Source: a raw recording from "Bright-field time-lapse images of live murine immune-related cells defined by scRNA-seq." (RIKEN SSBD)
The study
The depositors filmed single live mouse immune-related cells, then isolated each with an automated cell picker and assigned its type by single-cell RNA sequencing. One set covers three cell lines (T cell, leukemia, hematopoietic progenitor), the other primary blood mononuclear cells (CD4+ T, CD8+ T and B cells).

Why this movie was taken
It is one of many recordings pairing a cell's appearance over time with its sequenced type. This cell was typed as the T cell line; the file name suggests the three lines were imaged as a mixture. No treatment or control is recorded; medium, temperature and substrate are unknown. Greyscale bright field, Nikon Ti2-E, 20x objective, one focal plane, no fluorescent marker: brightness is optical contrast and depends on focus. 30 frames, 1 min apart, 0 to 29 min. The single panel is a 32 x 32 µm crop, enlarged 4x from 100 x 100 to 400 x 400 pixels (0.08 µm per pixel as shown; original sampling 0.32 µm), with fixed contrast and no frames dropped or averaged. The crop seems to be re-centred on the cell each frame (inferred), so travel cannot be read. Any other cell entering view is of unknown type.

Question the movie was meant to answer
What do the outline, size, surface and internal texture of this cell look like over 29 min, and do they change?

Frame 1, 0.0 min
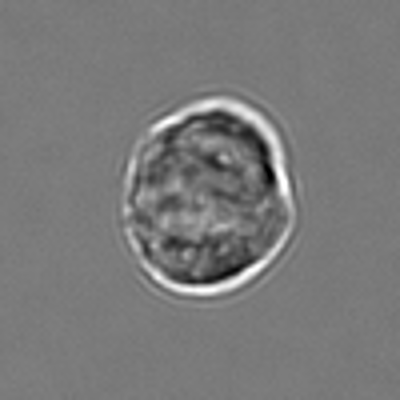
This is a single mouse T-lineage cell from a line that, like most such lines, is presumably cycling. It is about 13 by 16 µm, well above the roughly 6-8 µm of a resting primary T cell, as expected of a growing lymphoblast. In such cells a large nucleus fills most of the volume, and mitochondria, vesicles and ER crowd the thin cytoplasm around it. Beneath the membrane, an actin-myosin cortex under tension pulls the cell toward a sphere. Where the cortex weakens or actin polymerises, the surface can bulge or protrude within seconds to minutes. The recording asks how stable this outline and texture are over half an hour, in a cell whose type was later read from its RNA.

At the start the cell looks intact: its interior is finely mottled, without large vacuoles or fragmentation. Its refractile edge is strong round most of the outline but only about half as bright, and slightly beaded, on the side opposite the shoulder, where the membrane may be thinner-edged, folded or tilted. It is slightly elongated and not perfectly round. On one flank the contour angles outward into a low, smoother, paler shoulder, probably organelle-poor cytoplasm in a broad bleb or blunt protrusion, though a single frame cannot separate these. The small bright granules could be vesicles or lipid droplets. No nuclear boundary is clear in this focal plane, so I can't assign a cell-cycle stage.

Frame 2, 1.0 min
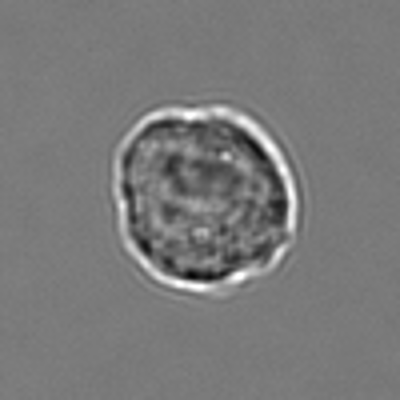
Within a minute the cell has gone from slightly elongated to nearly round, about 14.6 by 14.8 µm. Its projected area is almost unchanged, so it has redistributed its contents rather than clearly swollen or shrunk. The pale shoulder has lost its angular profile: its upper part is now a smooth curve with mottled cytoplasm close to the membrane, and a small notched lobe remains lower on that flank. Organelles refilling a retracting bulge as actomyosin reassembles beneath it would look like this, and the speed suits a bleb, though an actin-driven protrusion could also withdraw this fast.

Shallow dents have appeared at the top and on the opposite flank, so the cortex is probably pulling unevenly rather than simply relaxing. One bright granule stays in nearly the same place while much of the surrounding mottling is rearranged, by organelle movement or a slight change in focus. A partial roll of a loosely attached cell could also explain part of the new outline.

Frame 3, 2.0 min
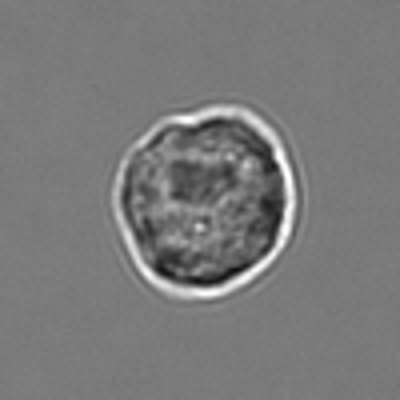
The cell has finished taking in the notched lobe on its lower flank: the contour there is now one smooth curve, with mottled cytoplasm close behind the membrane. The original shoulder therefore took about two minutes to disappear. That suits a bleb: in other cells blebs grow for some 10-30 s and are then pulled back over 1-2 min as cortex reforms inside them (PMC4632591). A withdrawing actin-based protrusion could take as long, so timing alone does not decide between them.

The cortex has not relaxed everywhere. The dent at the top persists and is more pronounced, with a flattened stretch beside it, while the dent on the opposite flank has smoothed out. Local differences in actomyosin tension or membrane folding would do this.

Two granules, one near the centre and one in the upper cytoplasm, keep nearly the same positions, which argues against a large roll during this minute. Between them, a darker patch about 4-5 µm wide stands out more clearly from the granular cytoplasm. It may be part of the nucleus, but slight refocusing could also reveal it.

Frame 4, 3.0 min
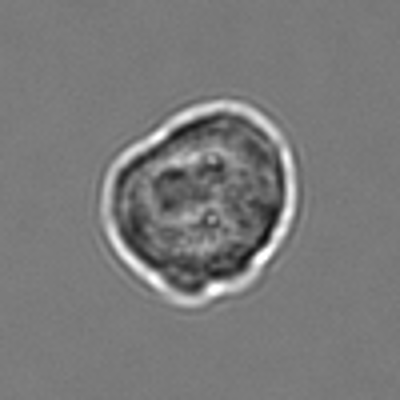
The cell is deforming a new part of its surface while probably also turning slightly. The underside, smooth a minute ago, now bears a small rounded lobe beside a sharp notch, with another indentation farther along the lower flank. Mottled cytoplasm already reaches into the lobe, so this is not the clear, organelle-free cap of a fresh bleb. Local cortical contraction pinching the membrane on either side, or a small actin-driven protrusion, would both fit.

The top dent has become a shallower concavity lying farther toward the opposite side of the cell from the old shoulder. The dark patch has shifted the same way, and the lower granule has moved about 1 µm in the opposite direction, as expected if the cell turned some 20-30° in the focal plane. The dent may therefore have been carried round while flattening. The rotation suggests weak attachment. The patch keeps its identity between the two granules, supporting a real internal region, perhaps nuclear, over a chance focus effect.

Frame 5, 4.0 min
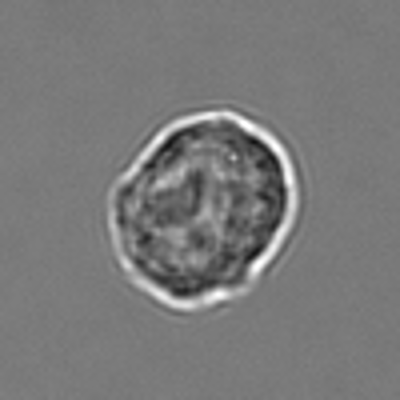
The cell is still reshaping its cortex piecemeal, without clearly changing size. On the underside, the small lobe has merged into a broad, blunt corner and its notch has opened into a shallow dip. That lobe therefore lasted only a minute or two, whether it was squeezed out by contraction or pushed out by actin. The neighbouring indentation on the lower flank persists, now with a small pale lip beneath it, perhaps a new organelle-poor bulge. The concavity near the top has straightened, and a small step has appeared farther down that side.

The organelles have not moved as one body. The upper granule has shifted nearly 2 µm away from the dark patch, the patch has stayed roughly in place but changed shape, and the lower granule is no longer bright, leaving at most a dark spot nearby. Rotation in the focal plane therefore did not simply continue. A tilt, vertical organelle movement or a focus change could explain this, so the patch's nuclear identity remains uncertain.

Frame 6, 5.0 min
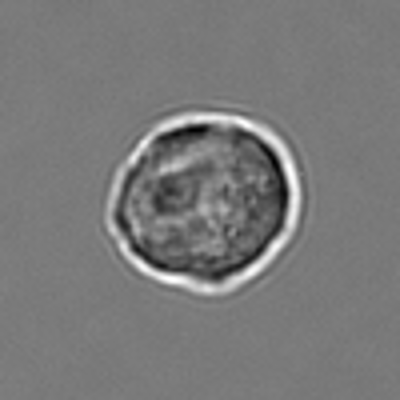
The cell has drawn in most of its irregular underside and is close to round again, about 15.5 by 14.7 µm against roughly 15 by 16 µm a minute ago. The blunt lower corner has retracted, and the indentation and pale lip on the lower flank have smoothed out, so that lip was short-lived or was absorbed into the new contour. A small pointed bump now sits at the bottom beside a shallow dip, and a low corner remains on the side opposite the old shoulder. Cortical tension is probably pulling the cell toward a sphere while local contraction or actin growth keeps deforming it.

The dark patch and the pale streak above it hold nearly the same positions, so a large in-plane turn is unlikely and the patch looks more like a lasting internal region. The upper granule is no longer evident. The broader bright edge and softer peripheral mottling suggest a focus shift or a taller cell, so organelle loss cannot be inferred.

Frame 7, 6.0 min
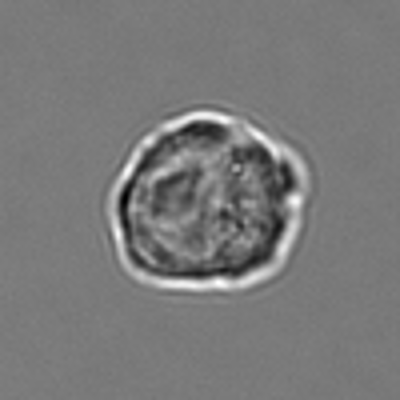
The cell has pushed out a new rounded lobe on the same flank as the original shoulder, about 4 µm wide and 1 µm high, with a sharp notch at its lower edge. It lacks the mottling of the main cytoplasm, and part of the old contour seems to continue across its base. This fits a bleb better than the earlier lobes did: membrane lifts off the cortex, pressure fills it with organelle-poor cytoplasm, and the old cortex remains beneath. A blunt actin protrusion, or a lobe turning into view, is still possible. Because the cell may have rotated, this need not be the same cortical patch.

Elsewhere, the pointed bump underneath has been drawn into a nearly flat edge, and the low corner on the opposite side has softened. The dark patch persists, now more clearly outlined by a pale border, strengthening the case for a lasting compartment, perhaps nuclear. A bright granule is visible again in the upper cytoplasm amid crisper mottling, so the blur at 5 min was probably partly focus.

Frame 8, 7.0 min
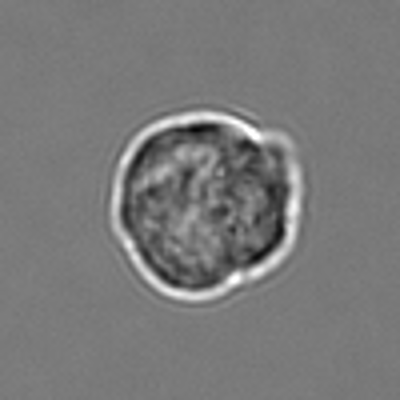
The cell has reorganised the old-shoulder flank and become nearly round again, about 15 by 15 µm. The broad lobe no longer stands out: most of that flank is smooth, with mottling close beneath it and no old contour visible inside. A smaller lobe, some 2-3 µm wide, now sits nearer the top, with a notch on its upper side. The first bleb may have retracted within a minute as its cortex rebuilt, with a new one forming beside it; alternatively, its lower part refilled and the rest was carried round.

The interior supports a small turn: the texture as a whole and the upper granule both shift by about 8° in the sense that would carry the lobe upward. A bright kink on the underside shifts by more, about 15°, so the surface is also sliding or deforming over the contents. That is enough to move much of the lobe, and one persistent lobe seems slightly likelier than two. The underside also rounded out beside that kink, which is now a distinct notch.

The dark patch has lost its border and looks more mottled, although the pale streak above it and much of the surrounding texture are still recognisable. A change of tilt or focus could blur a nucleus in this way, so its identity stays open.

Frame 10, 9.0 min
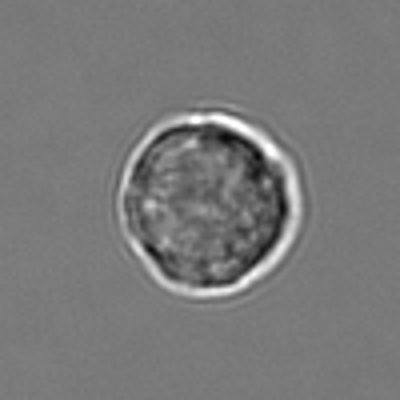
The cell has absorbed the small lobe near its old shoulder through local reshaping of the cortex. By 8 min the lobe had become a low pale bulge below a deep, bright notch, and the cell was angular, with a blunt lower corner and a concave stretch on the opposite lower flank. By 9 min the cell is rounder, about 14.6 by 14.9 µm: the corner has flattened, and only a shallow step marks the notch. Resealing of the membrane to a rebuilt, contracting cortex would fit, though withdrawal of an actin-based protrusion cannot be excluded.

The notch moved down its flank and then partly back, while the kink opposite shifted little, and not in the sense of a turn. Rigid in-plane rotation therefore explains this interval poorly, and cortical flow or uneven contraction is likelier.

The centre now looks more uniform, with bright granules toward the edge. That might be nucleus surrounded by organelle-rich cytoplasm, but no boundary is clear and focus has probably changed too.

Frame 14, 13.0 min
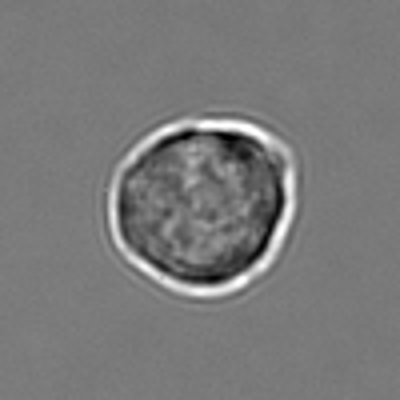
The cell has returned to pushing out its old-shoulder flank, this time as a blunt nose. The nose was there by 10 min and prominent at 11, with the contour drawn in on one side and flattened on the other. By 12 min its upper side had filled out, leaving a wider, angular flank. At 13 min the nose is gone, and a small pale corner remains farther up. The nose held its place for about two minutes, which is still within the life of a bleb in other cells (10-30 s of growth, then 1-2 min of retraction; PMC4632591), so its duration does not exclude one. Mottling extended partway toward it without a clear cap, which leans toward uneven cortical squeezing or an actin-supported protrusion. The pale corner could still be a small bleb.

Repeated activity on this flank hints at lasting polarity, although turning could bring different cortex there. Size stayed near 14-15 µm, arguing against marked swelling or shrinkage. A pale inner arc about 9 µm across at 11 min could suggest a nuclear edge, but it did not persist, so focus or diffraction could equally explain it.

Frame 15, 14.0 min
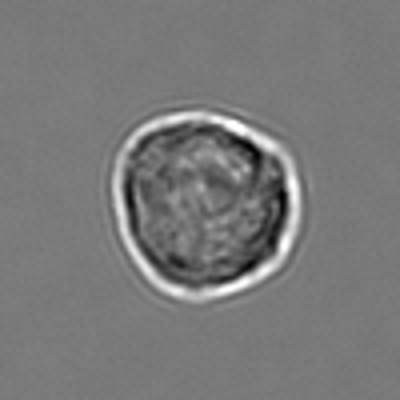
The cell is pushing out its old-shoulder flank again. The small pale corner left at 13 min has broadened into a rounded lobe about 3 µm wide, beside a newly flattened stretch of contour. A dark line about 2-3 µm long runs inward across part of its base, continuing the cell's dark inner margin. This could be old cortex left behind under a bleb, as at 6 min, but a membrane fold or the edge of an overlapping protrusion would look similar. The lobe already holds some pale mottling, so it is either being refilled or was never organelle-free.

Cortical tension is probably uneven elsewhere too: the opposite upper flank has filled out, while the lower old-shoulder side has straightened to a blunt corner. The cell measures about 15 by 15 µm, so clear swelling is not evident. Its internal texture has rearranged too much to follow individual granules. Partial rolling or refocusing may contribute, and the nucleus still cannot be outlined.

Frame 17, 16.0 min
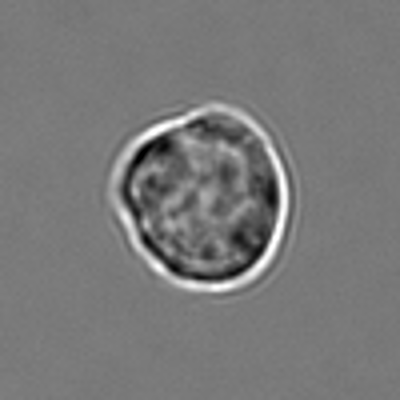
The cell first smooths the lobe on its old-shoulder flank, then abruptly raises another at its top. By 15 min the side notch and the dark line across the lobe's base have gone, leaving a broad, mottled corner, and the blunt lower corner has rounded out. A bleb refilling as cortex reforms beneath it would look like this, as would a membrane fold flattening. The cell did not turn measurably during that minute.

At 16 min a blunt lobe stands at the top, about 4-5 µm wide, and the old-shoulder flank is smooth. The lobe is paler than the cell body, and a dark line crosses its base, as at 6 and 14 min. A fresh bleb that left its old cortex beneath it fits well. A turn of about 70° in the focal plane could instead have carried the old-shoulder corner there, since the flattened stretch beside it and one dark spot would roughly agree. The rest of the outline and the internal texture do not match at that angle or any other, so such a turn is not established. Rolling out of the focal plane remains possible, and the much coarser mottling may reflect this or refocusing. A new corner above a shallow dip on the opposite flank shows that the cortex is deforming there too. Diameters of 14-15 µm give no clear sign of swelling.

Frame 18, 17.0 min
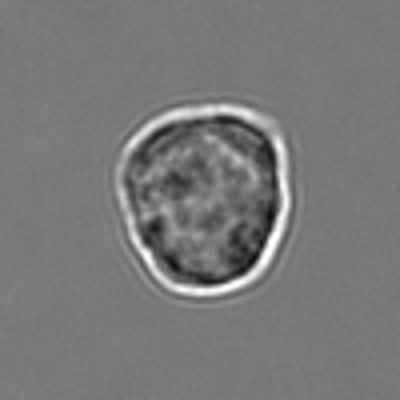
The cell has flattened the lobe at its top within a minute, as a retracting bleb would, though withdrawal of an actin-supported protrusion would look similar. The contour there is now a broad curve, and the notch beside it has filled out. On the opposite flank, the corner above the dip has also softened into a nearly straight side. A low, blunt corner now stands at the upper end of the old-shoulder flank, above a shallow concavity, so uneven cortical tension has probably changed place rather than relaxed. A turn of about 15° toward the old-shoulder flank fits much of the outline and, weakly, the internal texture. It would carry the lobe only part of the way to the new corner, and a cluster of dark specks in the lower cytoplasm barely moved, so local contraction or cortical flow is needed as well.

Beneath the new corner, a smoother band about 2 µm deep is bounded inward by a pale arc, a fainter version of which was visible a minute earlier. It may be organelle-poor cytoplasm or a nuclear edge, though parallel diffraction fringes there weaken either reading. The cell is about 14 by 15 µm, without clear swelling or shrinkage.

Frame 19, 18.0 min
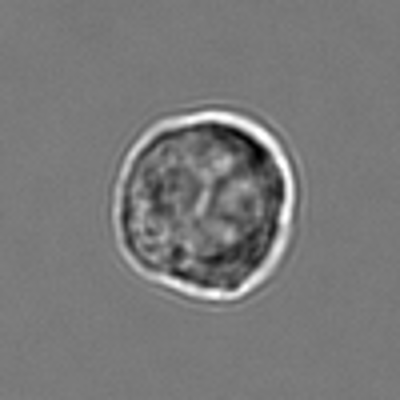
The cell has again redistributed its cortical tension and changed its visible interior within a minute. The upper old-shoulder corner is gone and the top is now a smooth, blunt curve, the concavity below that corner has filled out, and the lower opposite flank has rounded outward. The underside has flattened, and its end on the old-shoulder side is drawn into a sharp corner. Uneven actomyosin contraction that slackens in one place and tightens in another would do this. A turn of 35-40° in the focal plane could explain a few of these shifts, including one dark spot near the edge, but the outline and texture as a whole do not match at that angle. The cell may have rolled out of the focal plane, which would suggest weak attachment, but this is not shown.

Inside, the pale arc is gone, weakening its reading as a nuclear edge. A pale streak about 2-3 µm long now lies between more sharply defined regions, perhaps a nuclear fold or a gap between organelles, though tilt or refocusing could have revealed it. At about 14.5 by 15 µm, the cell shows no clear size change.

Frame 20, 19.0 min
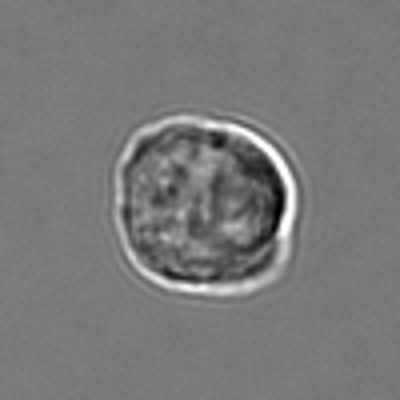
The cell now bears a rounded lobe, about 4 µm wide, on its lower old-shoulder flank, with a distinct notch at its upper edge. The dark inner margin of the cell continues across the lobe's base, as at 6, 14 and 16 min. This fits a bleb that has left its old cortex beneath, though a membrane fold or overlapping protrusion remains possible. A similar dark arc already crossed the base of the sharp corner at 18 min, so the lobe may be that corner rounding out under pressure rather than a wholly new site.

The cell has probably also turned slightly in the focal plane: the central pale streak swings by about 20°, while the texture as a whole fits about 10°. The lobe lies farther round the edge than this from the former corner, so it has spread along the flank rather than simply been carried. The streak's persistence makes it a likelier internal structure than a chance focus effect, but still not an identified nuclear fold. A new shallow dip beside the top shows separate cortical deformation. The cell's projected area is unchanged, so filling the lobe did not visibly enlarge it.

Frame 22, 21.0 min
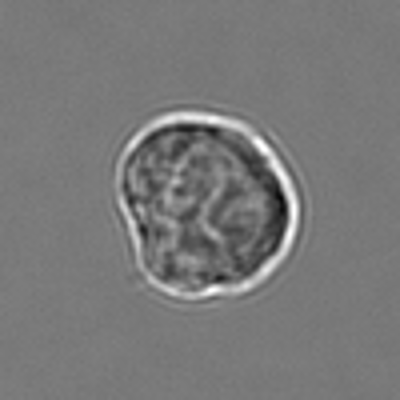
The cell has drawn in the lobe on its lower old-shoulder flank and reshaped the other side of its underside. By 20 min only a small pale corner beside a dip remained, so the lobe lost most of its relief within a minute, as a bleb refilling over a rebuilt cortex would. At 21 min that flank is smoothly rounded, the opposite lower flank has caved in, and a kink marks the underside. Between them lies a blunt lobe, 6-7 µm wide, with mottled cytoplasm nearly to its membrane. Uneven cortical contraction squeezing contents between two indented stretches fits better than a fresh bleb.

The central pale streak stays near the same place. By 20 min the internal texture had rocked back by about 10°, so the cell shows no sustained spin. The streak becomes a curved and then bent line bordering a smoother region. A folded nuclear edge or a cleft between organelles is possible, but focus also affects its sharpness. At about 14.5 by 15 µm, the cell shows no clear size change.

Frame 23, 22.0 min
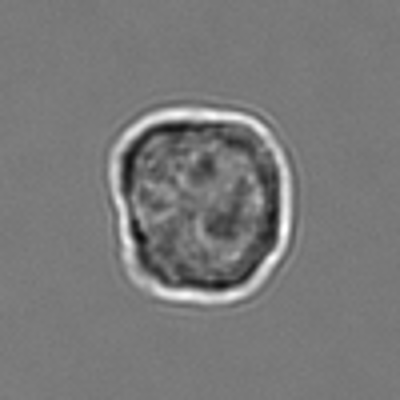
The cell is relaxing the pinched side of its underside while tension builds on the other. The underside kink has flattened, and the caved-in lower flank opposite the old shoulder now has only a shallow step. The blunt lobe has been reduced to a low corner with a thin pale rim outside the cell's dark margin, perhaps a small organelle-poor bulge, though overlapping membrane could look the same. The old-shoulder side has straightened, with a new dip low down. A 40° turn could carry the kink there, but a dark spot beside the caved-in flank and part of the central pale streak barely moved, so a shifting pattern of cortical contraction fits better.

The streak's long bent line has mostly gone, weakening its reading as a nuclear fold. Two dark patches, about 2-3 µm wide, now stand out and could be nucleoli, but the thicker edge suggests a focus or height change. The cell now measures roughly 14.5 by 15.5 µm, about 9% more projected area than a minute earlier. Flattening or refocusing could do this, so it is not evidence of swelling.

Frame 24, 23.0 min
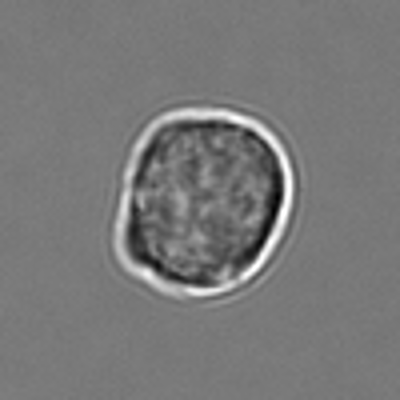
The cell has smoothed its old-shoulder flank, where the low dip has rounded out, while the opposite flank has drawn in above a blunt, more distinct lower corner. A turn of roughly 20-30° could explain much of the outline. The low corner, the dip beside it and the faint side step are all displaced in the same sense, from the underside up the flank opposite the old shoulder, as might happen in a weakly held cell. No internal landmark confirms it, so shifting cortical contraction alone remains possible, and rotation does not explain the vanished dip.

Just inside the corner, the cytoplasm looks smoother and darker than the mottled interior, so a small organelle-poor bulge is plausible.

The two dark patches have dissolved into fine, even mottling, leaving my suggestion that they were nucleoli unsupported, though tilt or refocusing could hide them. At about 14 by 15 µm, the cell has lost the extra projected area of the previous minute and its edge has thinned again, so that change was brief and not real growth.

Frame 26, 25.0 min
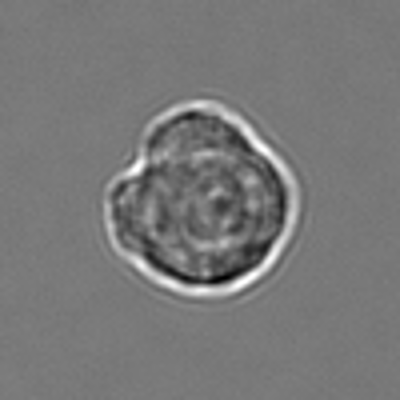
The cell has pinched its surface more deeply than at any earlier point, splitting its contour into lobes. At 24 min its top bulged on the side opposite the old shoulder, with pale, granular cytoplasm bounded at its lower end by a short dark line, while the outline there was still only slightly dented. By 25 min a sharp notch stood near that line, between a broad top lobe and a lobe formed from the old low corner. The line may have been an early membrane fold.

Both lobes contain mottled cytoplasm, so local actomyosin contraction squeezing contents aside fits better than fresh blebs. The facing upper old-shoulder flank is also slightly concave, so the top lobe is weakly necked. An early cleavage furrow is conceivable, but the indentation is lopsided and no chromosome plate or separated nuclei were seen.

A pale ring about 7 µm across now surrounds dark spots. It could be nuclear, but its concentric fringes also suggest diffraction. At about 15 µm across, the cell shows no clear swelling.

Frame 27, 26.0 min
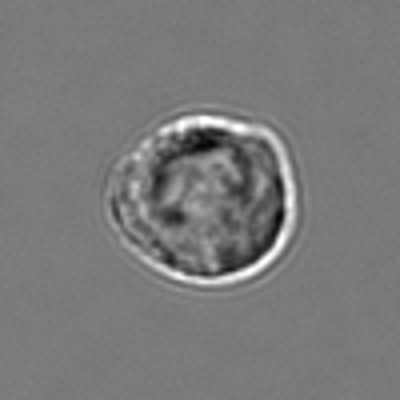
The cell has undone its deep pinch within a minute. The notch has opened, the top lobe has sunk back, and the outline is now egg-shaped, about 15 by 13.5 µm, with its blunt point on the side opposite the old shoulder. Release of local cortical contraction would do this, though rolling could have carried the notch out of profile. This quick loss makes the cleavage-furrow idea raised at 25 min unlikely. The projected area has fallen by roughly a tenth. The cell may have rounded up in height or rolled, so this doesn't establish volume loss.

Where the notch was, the smooth refractile edge has given way to a fainter, beaded one, with small bright specks along the membrane and in the granular cytoplasm beneath. Membrane gathered into folds or microvilli as the lobes merged is plausible, as is a thin, ruffling margin. This side has had the dimmer edge for most of the recording and was similarly faint at the start, so tilt or focus could also contribute.

A dark band now partly encloses a smoother central region about 7-8 µm wide, replacing the fringed ring. It could be the nucleus, or the edge of an overlapping lobe. On the upper old-shoulder flank, a shallow dent now sits beside a low rounded corner.

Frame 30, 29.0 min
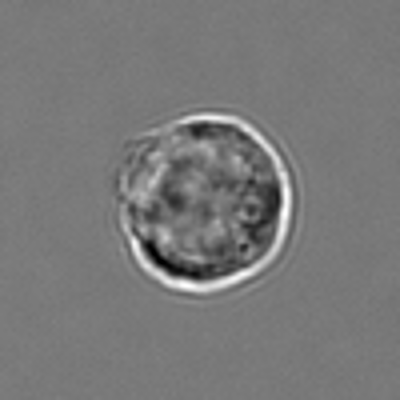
The cell ends with its protrusive activity on the side opposite the old shoulder. By 27 min the egg-shaped point had blunted, leaving a thin lip or spike about 2 µm long at its upper edge, and the old-shoulder dent and corner had smoothed away. The faint, beaded margin on that side persisted through 27 and 28 min, lying above a low corner at 28. By 29 min the upper part of that side carries a thin, pale lobe, about 5-7 µm along its base, with faint, layered edges. This favours an actin-supported ruffle or folded membrane over a clear, smooth bleb, though tilt could also weaken the edge.

Activity here weakens the case for lasting polarity on the old-shoulder flank, although turning could have relocated the site. A dark granule low on that flank and the margin opposite shift in conflicting senses, so rigid in-plane rotation doesn't explain this last change. The central band has dispersed, leaving the nucleus unresolved.

At about 14 µm across, the cell has kept the roughly one-tenth smaller projection it took on at 26 min, as a taller, rounder or tilted cell would. It has reshaped repeatedly for 29 min without division, fragmentation or sustained swelling.

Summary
This T-lineage cell behaves as a pressurised body inside a contractile actin-myosin cortex. Tension rounds it up, while local weakening, squeezing or actin growth probably deforms it, usually for only a minute or two. The cell took in an initial shoulder by 2 min, reshaped its underside at 3-5 min, and raised bleb-like lobes at 6, 14, 16 and 19 min. A blunt nose lasted about two minutes around 10-12 min. These durations are within the range of blebs in other cells, which grow for 10-30 s and retract over 1-2 min (PMC4632591), but one-minute sampling misses the growth phase, and actin-supported protrusions or squeezing could last as long. Small turns in the focal plane occurred, about 20° at 2-3 min and about 10° in alternating senses at 18-20 min. Larger turns suggested by the outline at 15-18 min were not matched by the interior. Its underside was pinched at 21 min, and a deeper notch at 25 min was gone by 26 min. From then its projection was about a tenth smaller, and it ended with a faint, layered lobe, more like a ruffle or folded membrane than a smooth bleb. The cell neither divided nor fragmented. These mechanisms are inferred from shape, since neither actin nor myosin was labelled.

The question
The movie answers this partly. Outline is answered clearly: the cell alternates between nearly round (5, 9, 29 min) and elongated, lobed or indented (0, 14, 21, 25 min). It stayed near 14-15 µm across, with brief elongation to about 16 µm. Projected area varied by several percent between minutes, partly with edge thickness and so probably focus, then stayed about 10% below its earlier mean at 26-29 min; volume was not measured. The surface is mostly smooth and refractile. One side, opposite the old shoulder, has a dimmer edge for most of the recording, faint and slightly beaded at 0 min and clearly beaded at 26-29 min. Internal texture varies from fine mottling to patches, streaks and granules, but focus, tilt and organelle movement cannot be separated. The nucleus was never securely identified. Of two other T-line cells filmed in the same way, one lobed similarly and the other showed a clear round body, probably the nucleus, about 11 µm across, so the type does not have one appearance.

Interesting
First, lobes recurred on one flank (6, 10-14, 19 min), with one at the top at 16 min, before activity appeared opposite (25-29 min). This could mean a weak or polarised cortical site that moves, but rolling could mimic it; confidence is low. Tracking labelled myosin and a surface bead at 2-5 s intervals would separate the two.

Second, a dark line ran across lobe bases at 6, 14, 16 and 19 min, and a similar arc underlies a lobe in another T-line cell. It could be old cortex beneath a bleb, or a membrane fold. Confidence is low to moderate. Labelling F-actin and membrane in rapid confocal stacks should show membrane leaving actin behind if these are blebs; blebbistatin should then reduce them.

Third, the margin became beaded and layered late on, as the projection shrank. This might mark a shift from pressure-driven to actin-driven protrusion, or simply tilt, since that side was already faint at the start. Confidence is low. Lowering Arp3 in primary T cells replaces lamellipodia with blebs (PMC7028084), so Arp2/3 inhibition should remove the layered edge and spare or increase the smooth lobes if the first reading is right. Longer focal stacks with labelled actin would test it; unfilmed or less-illuminated controls would check for light stress.

